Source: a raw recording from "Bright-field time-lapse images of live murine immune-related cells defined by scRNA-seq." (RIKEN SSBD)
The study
The depositors filmed single live mouse cells in bright field, then isolated each with an automated cell picker and profiled it by single-cell RNA sequencing, which gave its type. One set covers three cell lines (T cell, leukemia, hematopoietic progenitor); the other covers primary peripheral blood mononuclear cells (CD4+ T, CD8+ T and B cells).

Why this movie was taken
It is one of many recordings in the primary blood set, pairing a cell's live appearance with its sequencing-assigned type; it was not chosen for any event. It shows one primary mouse CD4+ T cell. Greyscale transmitted light, Nikon Ti2-E inverted microscope, 20x objective, one focal plane; there is no fluorescent marker, and brightness depends on optical contrast and focus. 30 frames, 1 min apart, 0 to 29 min. The field is a 32 x 32 µm crop, enlarged 4x (bicubic) from 100 x 100 px to 0.08 µm per pixel, with fixed contrast and no frames dropped or averaged; real detail is limited to 0.32 µm pixels. The crop appears re-centred on the cell in each frame (inferred), so travel cannot be read. No treatment, stimulus or control is recorded; medium, temperature and substrate are unknown.

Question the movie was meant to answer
What do the outline, size and internal bright-field texture of this cell look like over 29 min, and do they change?

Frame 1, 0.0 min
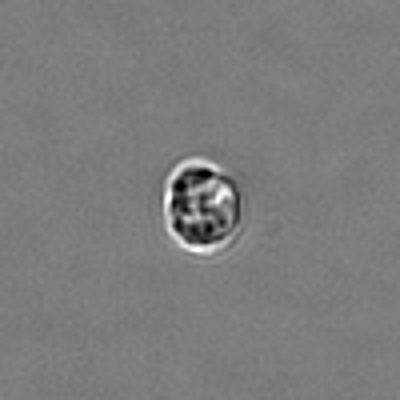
This is a single CD4+ T cell from mouse blood, the helper lymphocyte that reads peptide–MHC II through its T-cell receptor. In resting CD4+ T cells generally, a nucleus packed with condensed chromatin fills most of the cell, leaving a thin shell of cytoplasm with a few mitochondria and the centrosome. Cortical actin and myosin under the membrane keep the cell round, and in other T cells chemokine sets up a polarised form with a leading edge and a trailing uropod within a few minutes (PMC12457651). With no stimulus recorded, the movie tests how steady an isolated cell's size, outline and interior remain over half an hour before its RNA is read.

At the start the cell is compact and intact, about 6.5 by 8 µm to the outside of its bright rim, the size of a small resting lymphocyte rather than an enlarged, activated blast. It has no obvious uropod or long protrusion, but it does not look symmetric: most of the margin refracts strongly, while one flank has a thin, dark edge beyond a slight notch. That flank may be a thinner cytoplasmic bulge or part of the cell at another focal height, but slightly oblique illumination could also dim one side: round, steady cells in the same set show a rim that is weaker on one fixed side. The coarse internal patches probably combine chromatin clumps and organelles, which unlabelled bright field cannot separate.

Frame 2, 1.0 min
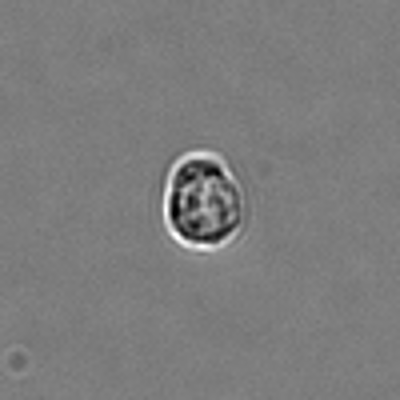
Within one minute the T cell goes from a rounded outline to a slightly pear-shaped one, so its shape is not fixed even without a recorded stimulus. One end now forms a narrower, rounded cap that meets the broader body at a shallow shoulder. The cell's long axis is only a few tenths of a micrometre greater, close to the resolution limit, and its width is about the same, so there is no sign of swelling or shrinkage.

The cortex could be doing this: where actomyosin tension is uneven, cytoplasm is pushed toward the softer side. Yet the coarse internal patches have also rearranged, and the thin flank has lost its strong dark edge as its notch opened into the shoulder. Such a change throughout the cell fits a loosely attached cell rolling or tilting, or a small focus shift, at least as well as organelle movement. The narrow cap is not yet evidence of a leading edge or uropod; a lasting, growing asymmetry would favour active polarisation.

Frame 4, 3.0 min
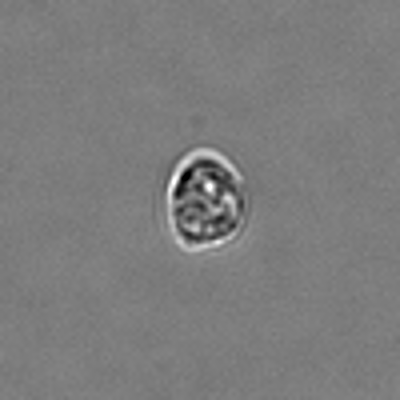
The T cell keeps reshaping itself from minute to minute without settling on one axis. The narrow cap and shoulder seen at 1 min do not last. By 2 min the cell is rounder and bulges by somewhat under 1 µm on the thin flank, whose margin is irregular and lacks the strong refractive rim. By 3 min that bulge has drawn back and the cell is egg-shaped, with a tapered end and a blunt corner at the opposite end.

Short-lived bulging and recoil would fit a cortex whose actomyosin tension varies locally, with cytoplasm pushed out where it is weak. The weak rim has stayed on the same side throughout, but that cannot show that the cell has not turned, because uneven illumination would also hold it on one side; tilting or a focus change could explain part of the reshaping. A compact bright spot is present at both 2 and 3 min. It may be a vesicle or other refractile organelle, or light focused by the nucleus. Sustained polarity is still not evident.

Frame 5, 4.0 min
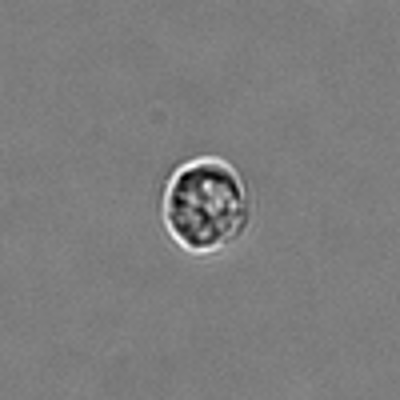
The T cell rounds up again, undoing most of the egg shape it had at 3 min. Its long axis shortens by about half a micrometre and it widens by nearly as much, while its projected area hardly changes. It has therefore probably redistributed its cytoplasm, not gained or lost volume. The tapered end broadens and the blunt corner smooths, as would happen if cortical tension evened out, although tilting of the cell could give the same outline.

The weakly refracting flank persists, but its gap in the bright rim now lies nearer the formerly blunt end, with a thin, dark edge and slight notch like those at 0 min. A thin lobe of cytoplasm that shifts along the flank would explain this, as would a small turn of the cell. The compact bright spot remains near the same end but is smaller and dimmer, and the patches around it have rearranged. Without a lasting front or rear, this still looks like shape fluctuation, not polarisation.

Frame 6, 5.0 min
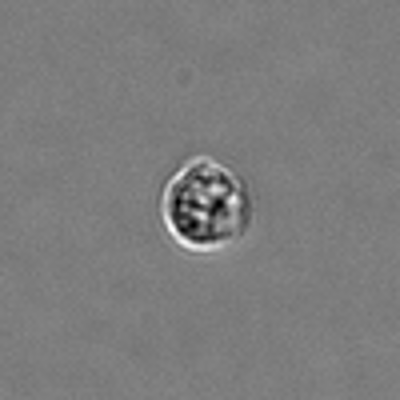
The T cell loses the rounded form it had at 4 min and draws one end into a blunt point, apparently the end that also tapered at 3 min. The sides leading to the point have flattened, the rim there is thinner and less refractive with a small kink beside the tip, and the opposite end is smoothly rounded. Overall length and width change by only a few tenths of a micrometre, so again the cell probably redistributes its contents without changing volume.

A local push of actin or cytoplasm against a softer patch of cortex could raise such a point, as could a membrane fold or small attachment pulling there. The weakly refracting flank now forms a longer, smoother dark-edged margin outside a pale zone, which suits a thin lobe of cytoplasm spreading along that side. The internal patches rearrange almost completely, however, so tilting or a focus change remains possible. A recurring taper hints at a preferred axis, but one minute does not establish polarity.

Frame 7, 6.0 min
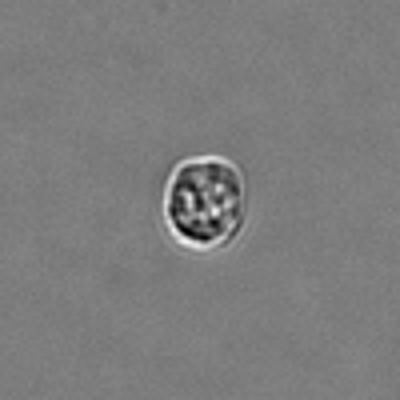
The T cell loses its point within a minute and draws in the thin flank, so the taper at 5 min was another brief fluctuation. The pointed end becomes broad and slightly flattened, with a continuous refractive rim and no kink, which weakens my earlier hint of a preferred axis. The cell narrows by roughly half a micrometre while its length barely rises, yet its projected area stays the same within a few per cent, because the end that was pointed has filled out. That is redistribution of cytoplasm or a turn of the cell, with no sign of volume loss; cortical tension evening out the margin would do it.

What remains of the weak flank is a short, dark-edged crescent near the blunt end, lying outside a bright rim that now almost encloses the cell. A thin lobe pressed against a thicker body, probably the nucleus-filled part, would give that layering, but so can optics alone, since round cells in the same set show similar crescents on one side. The internal patches have rearranged again, including several compact bright spots that cannot be matched to earlier ones, so tilting or a focus change still contributes uncertainty.

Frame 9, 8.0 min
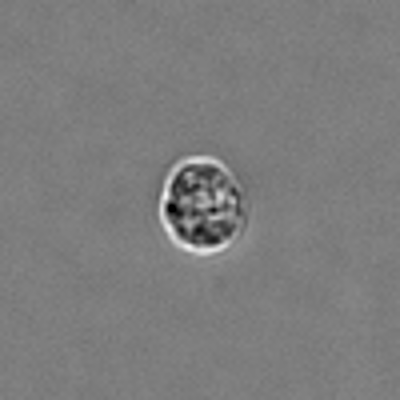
The T cell shifts its thin, weakly refracting margin around the blunt end and back again within two minutes, while its body stays compact. At 7 min the cell is a slanted oval. The strong rim breaks up at the blunt end, and faint dark-edged layers flank it on both sides, so the thin region is not confined to one flank as I suggested at 3 min. By 8 min the cell is a broad egg with a continuous rim around that end, and the weak, irregular margin is back on its original flank. A soft lobe of cytoplasm sliding around the nucleus could do this, but so could the cell rocking on a loose contact.

A compact, very dark spot now lies just inside the membrane opposite the weak flank, where none was evident at 7 min. It may be a granule, lipid droplet or organelle cluster brought into focus. Size differs only slightly from 6 min, and no lasting polarity appears.

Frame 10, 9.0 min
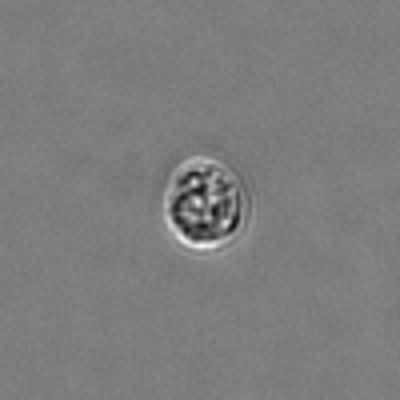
The T cell keeps a compact egg shape, but its optical appearance changes almost everywhere, most simply because it rose, sank or tilted relative to the focal plane. The strong rim fades around most of the cell and stays bright only at one end, while faint fringes appear outside that end and the formerly weak flank. Such a broad change within a minute is hard to explain by local cytoplasmic flow alone. The outline is a few tenths of a micrometre smaller, too little to call volume loss when the edge itself has changed contrast.

The very dark spot opposite the weak flank is gone, so at 8 min it was probably a focus-dependent feature. Dark curved bands now enclose several bright spots, with a wider pale margin toward the dim end. The bands may trace the nuclear edge or chromatin clumps beneath a cytoplasmic shell, with a gap between two of them perhaps a nuclear indentation, but unlabelled contrast cannot confirm this. No leading edge or uropod has formed.

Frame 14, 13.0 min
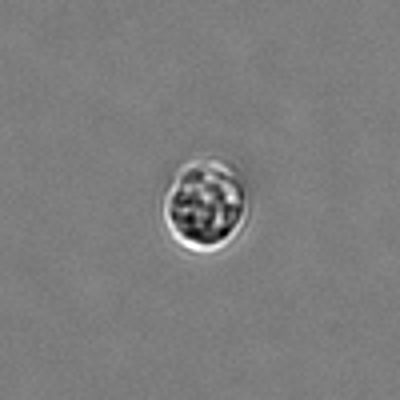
The T cell stays within about a tenth of its projected area but cycles through several appearances in four minutes, most likely because the whole body rocks, rolls or moves through focus, with some real reshaping on top. By 10 min it has rounded up from the egg shape, and the weak flank again shows a dark crescent outside a bright inner arc, as at 6 min. That layering recurs on this flank through 12 min, but it does not prove a cytoplasmic lobe: round cells in the same set that never bulge show similar crescents on one fixed side, as slightly oblique light would give.

At 11 min the rim breaks up and the opposite margin looks ragged. Membrane ruffling could add to this, but the compact rim is back a minute later, which argues against membrane damage or a lasting protrusion. By 13 min the layering lies toward one end, which forms a narrower cap with a shoulder, much like that at 1 min, while the other end is smoothly rounded and strongly refractive. This cap changes the outline itself, so uneven cortical tension may be pushing cytoplasm there, but a single frame of it does not establish a leading edge or uropod.

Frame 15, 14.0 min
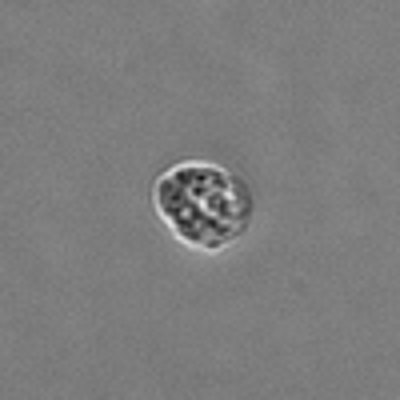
The T cell broadens by about 1.3 µm across its flanks, the largest shape change so far, as a thin lobe opens on the original weak flank and the opposite side juts into a blunt corner. Length barely changes, so the cell covers about a tenth more area. It has probably flattened or turned a broader face toward us, because real swelling this fast would be unusual and would not leave its length unchanged.

The lobe is now a pale, dark-edged crescent reaching 1 to 1.5 µm beyond a bright, broken inner arc. Its low contrast suits thin, organelle-poor cytoplasm beside a thicker, nucleus-filled body. Because the outline itself bulges here, lighting or focus alone is a poor explanation, unlike for the weak rim of earlier frames. Actin-driven spreading could produce it, as could a bleb-like bulge through softened cortex; in other T cells, lower cortical tension gives transient balloon-like protrusions (PMC7028084).

The narrow cap of 13 min is gone, and the strong rim has weakened, consistent with flattening but also with tilt or defocus. The lobe and blunt opposite side resemble early polarisation, but the lobe must persist before it can be called a leading edge.

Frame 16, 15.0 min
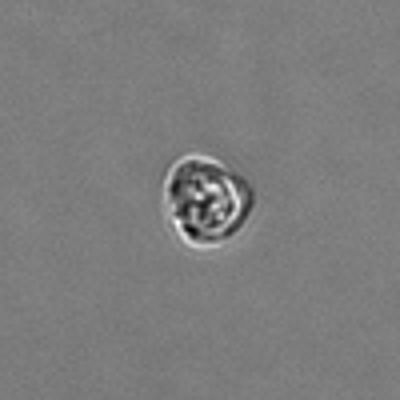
The T cell draws in by roughly 0.6 µm across its flanks and barely lengthens, reversing a little under half of the broadening at 14 min. So rapid a return favours a change of shape or tilt over swelling. The thin lobe persists on the same flank but is now a narrower crescent, about 1 µm deep, with a much darker edge and a blunt corner. Cortical contraction could have pulled the lobe back against the body and thickened it, although a shift in focus would also darken its margin.

The bright inner arc is now smooth and nearly continuous from the lobe round toward one end. It probably marks the surface of the thick, nucleus-filled body, or the nuclear edge itself. On the opposite flank the angular outline has rounded, but the rim has a small break beside dark patches, perhaps a membrane fold or a tilted edge. The blunt corner in the outline supports a real lobe in this frame, yet its retraction weakens the case for an advancing leading edge.

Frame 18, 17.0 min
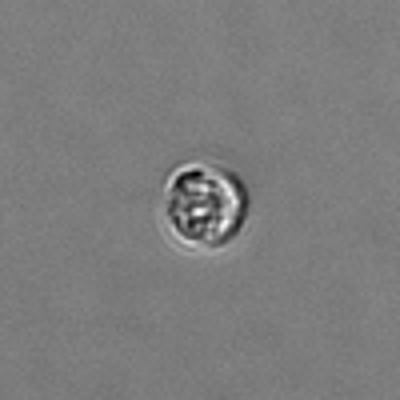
The T cell's flank lobe draws back against the body over two minutes and the cell rounds up, so the bulge that opened at 14 min did not become a leading edge. At 16 min the cell is still as wide as at 15 min, a slanted oval with a strong rim on the opposite side, but the lobe is only a narrow dark band beside a bright inner arc. By 17 min the blunt corner has smoothed into a dark crescent well under 1 µm deep, hugging most of that flank. The cell is then about 0.3 µm smaller each way than at 15 min, which does not establish volume loss.

Cortical actomyosin contraction, which in other cells retracts blebs, could have drawn the lobe in. Tilting could also hide it, and the weakened opposite rim with faint outer fringes at 17 min suggests some focus change. The coarse patches now lie away from the crescent behind a pale band, perhaps organelle-poor cytoplasm beside an off-centre nucleus. With the bulge gone from the outline, the crescent that remains could owe as much to lighting from one side as to a thin lobe.

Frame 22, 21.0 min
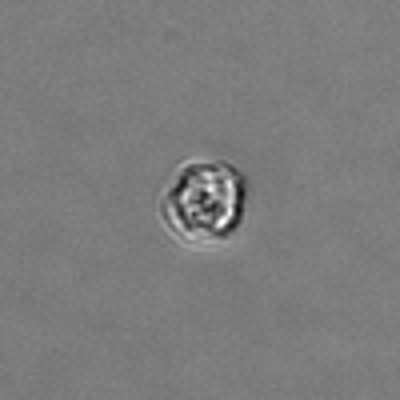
The T cell opens a flank lobe again and draws it back, a weaker echo of the change at 14–17 min. By 18 min the lobe is a pale, pointed bulge, and the cell is about half a micrometre longer but no wider overall, with a shallow indentation on the opposite flank and a bright band across its body. Its projected area stays the same. By 20 min the cell is rounder and undivided, so that band was not a lasting furrow. Locally weakened cortex followed by actomyosin recoil could explain the bulge and its loss, though tilting could too.

The lobe's edge is thin and ragged at 19 min, perhaps from ruffling, and by 21 min the familiar dark crescent with its bright inner arc is back on that flank. The opposite flank now has a corner and a layered margin running toward one end, so thin cytoplasm may surround more of the body, or defocus fringes may add layers there. The cell covers slightly less area than at 17 min, and no lasting front or rear forms.

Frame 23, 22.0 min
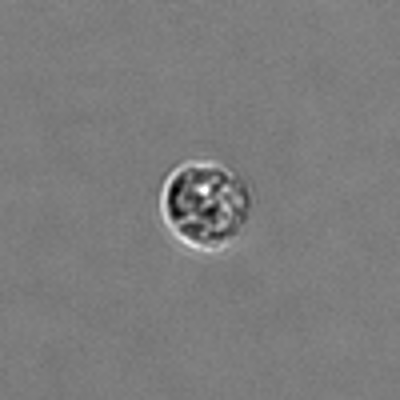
The T cell becomes nearly circular again within a minute, so the corner and layered margin opposite the weak flank were transient. It widens by about half a micrometre and covers nearly a tenth more area, but its edge sharpens at the same time, so this need not be growth. A smooth, strongly refractive rim now runs around that side and much of both ends. This makes my 21 min suggestion that thin cytoplasm surrounded more of the body less likely, and tilt or defocus the better explanation for the layers.

The weak flank changes in the opposite way: its dark crescent and bright inner arc give way to a faint, ragged margin, as at 2 and 8 min. A thin lobe relaxing or ruffling there would fit, but so would the cell tipping so that this flank leaves focus while the other enters it. The simultaneous change on both sides favours some tipping.

A compact bright spot and several dark patches stand out inside, perhaps organelles and chromatin clumps, but cannot be matched to earlier ones. One side still refracts less than the rest, without a leading edge or uropod.

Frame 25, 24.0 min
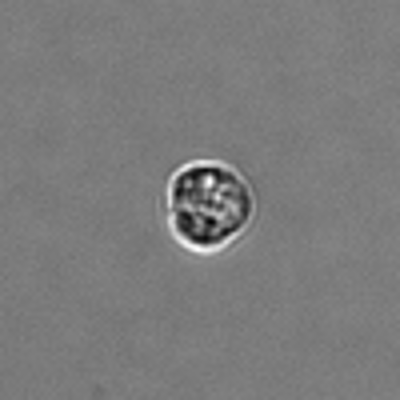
The T cell stays compact and nearly constant in size, but within two minutes its weakly refracting flank gains a rim. At 23 min that flank is still ragged, with a small gap, while the rim elsewhere fades and the interior looks finer-grained. By 24 min a strong rim encloses almost the whole cell, thinner along the formerly weak flank. Cortical tension could have pulled the thin lobe smooth against the body, but the simultaneous change in rim and interior suggests that the cell also tipped or moved through focus.

The opposite flank has flattened and its rim now has a narrow break, somewhat like the one at 15 min. A membrane fold or local dip in the cortex could produce this; it is too small and new to call a cleft or a uropod. The dark patches and bright spot have shifted, but cannot be followed reliably through 23 min. Overall, the cell still fluctuates without forming a lasting front or rear.

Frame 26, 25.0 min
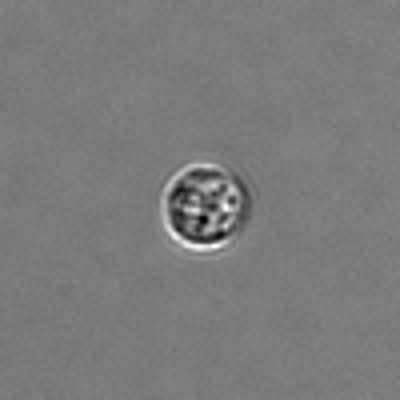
The T cell rounds up within a minute, and the layered margin reappears on its usual flank. The cell shortens and widens by roughly 0.4 µm each way, so it has probably changed shape or tilted without changing volume. The weak flank swaps its thin bright rim for a dark crescent a little under 1 µm deep outside a bright inner arc, the layering seen at 10–12, 17 and 21 min. A thin lobe hidden or flattened at 24 min could have returned, but a crescent that always comes back on one side, while the interior reshuffles, is also what oblique lighting of a rocking cell would give; round cells in the same set show it too.

The opposite flank bulges out smoothly and its rim break closes, so the break was not a stable fold. Evening cortical tension could do this, but the rim there also dims, which suggests some tipping.

A very dark spot stays in nearly the same place across both frames, perhaps one organelle or chromatin clump. Most other patches rearrange, and smaller dark spots now line the inner arc. No leading edge or uropod forms.

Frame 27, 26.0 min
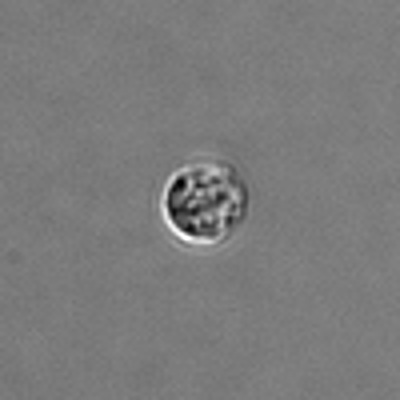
The T cell's weak flank changes from a smooth crescent into a lumpier bulge within a minute, with a shallow notch at each end where it meets the rounded body. The bulge reaches no farther out, so this is a change of form, not an advance. Uneven cortical contraction or small ruffles could crease the margin this way. The bright inner arc has broken into patches, and dark spots now lie close to the flank's edge. Organelles may have moved there, or a tilted cell may be showing body and lobe overlapping.

The cell shortens by about 0.7 µm along the axis parallel to this flank, while its width barely changes, so it covers slightly less area; tilting could hide that part of the cell without any loss of volume. The opposite rim stays smooth and strongly refractive, but broader outer fringes there suggest some focus change. The very dark spot I suggested might be one organelle at 25 min is gone from its place, and another lies just inside the opposite membrane, so that identity now looks unsafe. No leading edge forms.

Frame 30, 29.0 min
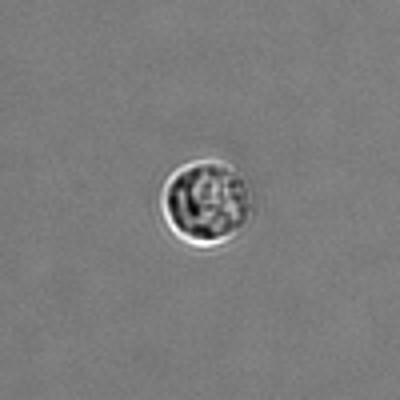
The T cell goes through one more brief cycle of reshaping and ends nearly round, about 7 by 7.5 µm, with almost the same projected area as at the start. At 27 min it lengthens by about 1 µm and narrows by roughly half that, forming a pear shape with a blunt cap like those at 1 and 13 min. By 28 min the cap is gone and the usual flank again carries a dark crescent outside a bright inner arc; by 29 min this gives way to a faint, ragged margin, as at 22 min. Local cortical softening and actomyosin recoil could drive the pear shape, but layers opposite the weak flank at 27 min and a largely rearranged interior suggest that tilting or focus contributes.

Over 29 min the cell stays compact, with no sustained growth, division or membrane collapse, and its projected area varies by only about 4% around its mean. No lasting leading edge or uropod forms. Other cells of the set, also with no recorded stimulus, range from round and almost still to crawling with a clear uropod, so this one sits near the quiet end, though shape alone cannot establish activation state. The weak rim stays on one side, which may be lighting as much as biology. The coarse texture never stabilises enough to follow individual organelles.

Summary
This CD4+ T cell, a small helper lymphocyte from mouse blood, stayed compact for 29 min while its outline changed almost every minute. In such cells generally, a large nucleus fills most of the volume and cortical actomyosin keeps the thin surrounding cytoplasm rounded. Here the shape changes were brief: a taper at 3 min, a blunt point at 5 min gone by 6 min, and pear shapes at 1, 13 and 27 min. At 14 min the cell broadened by about 1.3 µm as a thin, pale lobe opened on one flank; it drew back by 17 min, and a smaller bulge came and went around 18–20 min. That flank refracted weakly throughout, but some of this may be lighting, because round, steady cells in the same set also have a rim that is weaker on one fixed side. Local cortical softening and contractile recoil could drive the bulges, but rocking or focus shifts probably added to them. No lasting leading edge or uropod formed, and the cell neither divided nor visibly broke down.

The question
The movie answers partly. The outline clearly changes: an asymmetric oval at 0 min, pointed at 5 min, broad with a flank lobe at 14 min, and nearly circular at 22 and 29 min. Size changes little overall, from about 6.5 by 8 µm to about 7 by 7.5 µm, with a projected area that varies by about 4% around its mean. The area gain of about a tenth at 14 min largely reverses within minutes, which favours flattening or turning over swelling. Volume cannot be measured from one focal plane. The texture stays coarse, but its patches rearrange throughout, and the broad change at 9 min points to focus or tilt. The movie cannot identify organelles or separate their movement from whole-cell motion.

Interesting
1. The weak margin keeps returning to the same side while the interior reshuffles every minute. If the whole cell were rolling, a lobe fixed to it should move around with it, so oblique illumination is a strong candidate; a round CD4+ T cell and a round B cell from the set show the same fixed weak side, in different directions. An off-centre nucleus with cytoplasm, and perhaps the centrosome, on that flank remains possible. Confidence in a true cell asymmetry is low. Rotating the dish under the same light, or imaging DNA and membrane dyes in z-stacks, would test this.

2. The flank bulges at 14 min and more weakly at 18 min, and neither bulge advances. Because the outline itself changes, lighting alone cannot explain this. It could be blebbing or abortive protrusion; in other T cells, lower cortical tension gives transient balloon-like protrusions (PMC7028084). Confidence is low to moderate, because tilting could mimic it and two events do not establish a rhythm. Imaging LifeAct and a membrane marker every few seconds, with and without myosin or Arp2/3 inhibitors, and adding chemokine would separate these options.

3. Cells in this set with no recorded stimulus behave very differently: some stay round, this one fluctuates, and two CD8+ T cells form long protrusions or a uropod. Their interiors rearrange between frames even when the outline stays round, so texture change alone does not show reshaping. Rolling on a loose contact could explain it, as could organelle or nuclear movement. Confidence in rolling is moderate. Fast three-dimensional imaging of labelled nuclei and mitochondria, comparing loose with gently immobilised cells, would test it.

